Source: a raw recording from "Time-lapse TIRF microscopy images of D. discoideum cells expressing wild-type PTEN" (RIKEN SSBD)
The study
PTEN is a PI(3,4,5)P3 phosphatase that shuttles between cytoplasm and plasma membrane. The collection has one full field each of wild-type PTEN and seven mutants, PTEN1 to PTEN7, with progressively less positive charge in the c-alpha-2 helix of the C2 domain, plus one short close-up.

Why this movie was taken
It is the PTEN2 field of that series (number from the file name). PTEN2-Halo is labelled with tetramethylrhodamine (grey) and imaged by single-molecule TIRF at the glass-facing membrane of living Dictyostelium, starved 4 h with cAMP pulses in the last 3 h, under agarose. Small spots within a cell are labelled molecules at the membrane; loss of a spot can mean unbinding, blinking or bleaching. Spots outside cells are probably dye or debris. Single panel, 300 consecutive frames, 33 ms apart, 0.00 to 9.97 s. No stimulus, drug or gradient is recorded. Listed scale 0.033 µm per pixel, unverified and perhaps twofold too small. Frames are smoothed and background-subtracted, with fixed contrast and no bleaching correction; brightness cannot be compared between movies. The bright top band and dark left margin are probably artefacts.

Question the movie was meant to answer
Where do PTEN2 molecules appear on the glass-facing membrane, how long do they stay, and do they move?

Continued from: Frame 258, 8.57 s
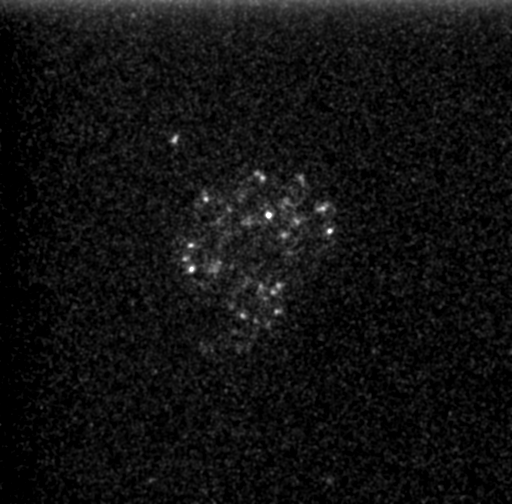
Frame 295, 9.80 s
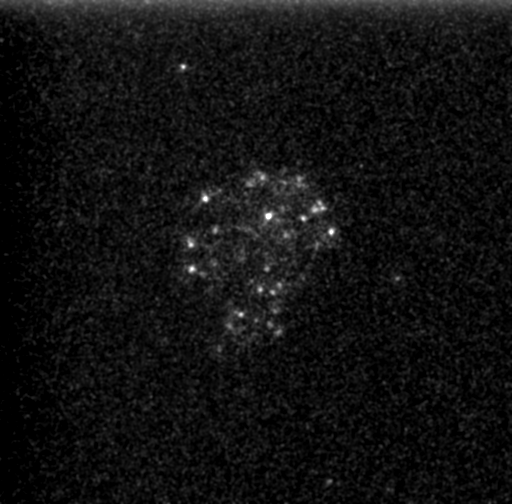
PTEN2 still combines long holds with rapid exchange, and some interior molecules that look anchored may now be shifting. The very bright one below the upper margin, which landed at about 8.27 s, keeps its site to 9.80 s. That is about 1.5 s, long for the interior though far short of the oldest rim sites; rebinding at the same site could look identical. The two opposite-rim anchors and the dense group's edge molecule also persist, while the molecule newly seen between those anchors is lost by 8.77 s.

Toward the dense group, a molecule that landed by 8.23 s holds one place to 9.70 s, another stay of about 1.5 s; one frame after it is lost a spot appears slightly nearer that edge, at 9.77 s, and remains at 9.80 s. Another, seen by 9.40 s, shifts slightly and leaves its site soon after 9.60 s. Because the bright neighbour stays put, whole-cell drift is unlikely; release into slow diffusion, a short hop or replacement could explain both.

A sharp lower-interior molecule at 8.97 s is gone by 9.20 s, and the flank row gains an inner member by 9.60 s. The footprint still gives no clear front or rear.

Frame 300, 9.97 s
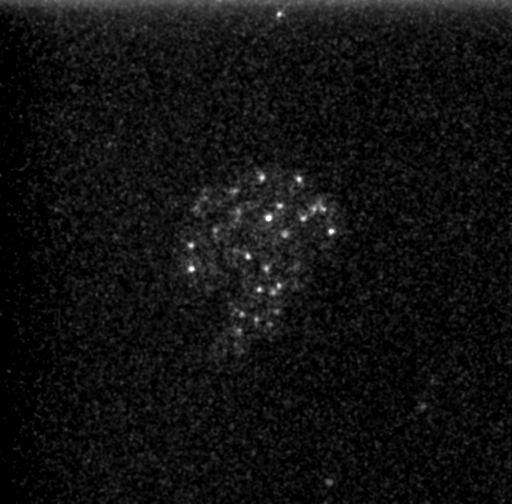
PTEN2 ends the movie still combining lasting holds with fast exchange. The very bright interior molecule below the upper margin, two close rim anchors, the edge molecule on the other side and the flank trio all keep their sites, giving the first a stay of about 1.7 s. A central molecule lands by 9.87 s and stays fixed to 9.97 s. Another appears beside the very bright one by 9.90 s, while a third, a little below it, is strong only at 9.90 s.

The highest anchor on the rim opposite the former dense group, whose site had been filled since 0.00 s, dims from 9.84 s, is drawn out by 9.90 s and is lost at 9.94 s, when a faint streak runs along that edge. Release into lateral diffusion is possible, but separate loss and a passing mobile molecule fit too. Even the longest holds are thus reversible, or their dyes mortal.

Overall, PTEN2 lands across the contact membrane, with long nearly immobile stays, brief stays and probable diffusion. Bleaching and blinking blur the lifetimes, and this one cell alone cannot show what the lost charge changed.

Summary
PTEN2, a charge-reduced PIP3 phosphatase, exchanges between the cytoplasm and the glass-facing membrane of one starved cell. The contact footprint, with its narrow dim lobe, changes little for 10 s, so neither front nor rear can be assigned. At 0.00 s about twenty spots lie mostly around the rim, with a dense lateral group. By 3.47 s this group has lost its inner members and become a row along the edge, and by 7.17 s it is sparse. The number of sharp spots in the whole cell falls only slightly (about 26 to 23), so new landings nearly balance loss and the thinning is local.

Meanwhile, molecules appear and end individually. Most last only tens to hundreds of milliseconds, and flank clusters form and thin, as at 4.4-4.7 s. Some rim sites stay occupied throughout. Others end abruptly after long holds: the molecule just inside the dense group at 3.80 s, a dense-group member at 4.57 s, an upper-margin one at 5.6-5.7 s. The interior carries shifting haze, clear at 7.17 s, that is probably mobile PTEN2. A bright interior molecule that lands at about 8.27 s is still fixed at 9.97 s. The remaining positive charge, or other contacts, thus permits both brief and prolonged binding.

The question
The movie answers this partly. Where: PTEN2 lands in rim and interior roughly in proportion to their area, but nearly all stays over 3 s (16 of 17) lie in the outer half of the footprint. How long: of spots seen to land and last at least 0.1 s, roughly a fifth last over 0.5 s and a tenth over 1 s, while about seven sites stay filled for 10 s, possibly by successive molecules. Blinking and stuck dye prevent true lifetimes from being read; bleaching matters mainly for the longest stays, as immobilised PTEN-Halo bleached at about 0.1 per second in other work [PMC3542079]. Movement: most sharp molecules barely move, one rim molecule shifts along the edge (2.5-3.2 s), and streaks and haze at 5.07 and 7.17 s suggest faster diffusion that this exposure blurs. Judged the same way, over a third of landings last beyond 0.5 s in the wild-type field and about a tenth in PTEN7. That order fits weaker holding as charge is lost, but one cell each, at different contrasts, cannot establish it.

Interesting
1. Fixed sites stay occupied: the lower anchor opposite the dense group shifts by only about a pixel in 10 s. Known PTEN states still diffuse, at about 0.01 square micrometres per second or faster [PMC6203803], so these sites look scaffolded or stuck. No comparably bright new spot on the bare glass lasted beyond about 1.3 s, which weakens, but does not exclude, dye trapped beneath the cell. Confidence is high for the positions, low for the cause. Test with Halo-only and dye-only controls, and co-image actin, clathrin or adhesion markers.

2. The upper anchor on that rim brightens at about 2.5-2.8 s, slides inward by about 0.17 micrometres (listed scale) between 4 and 8.5 s while its neighbours hardly shift, dims, and is lost at 9.94 s. This could be slow local membrane flow or rim retraction, or replacement by a neighbour. Confidence is high for the shift, low for the cause. Track it with a membrane marker.

3. Landing is spread out but long holding is at the rim, so the rim pattern may come from slower release rather than faster arrival. Confidence is moderate, as few long stays are counted and the rim may lie closer to the glass. Test with many cells and a membrane marker.

4. The fixed and blurred populations overlap in the interior, and possible captures occur, as at 5.67-5.70 s. PTEN2 might switch between mobile and held states. Confidence is moderate for two populations, low for switching. Test with faster exposures, a photostable dye and state-based tracking, against wild type.

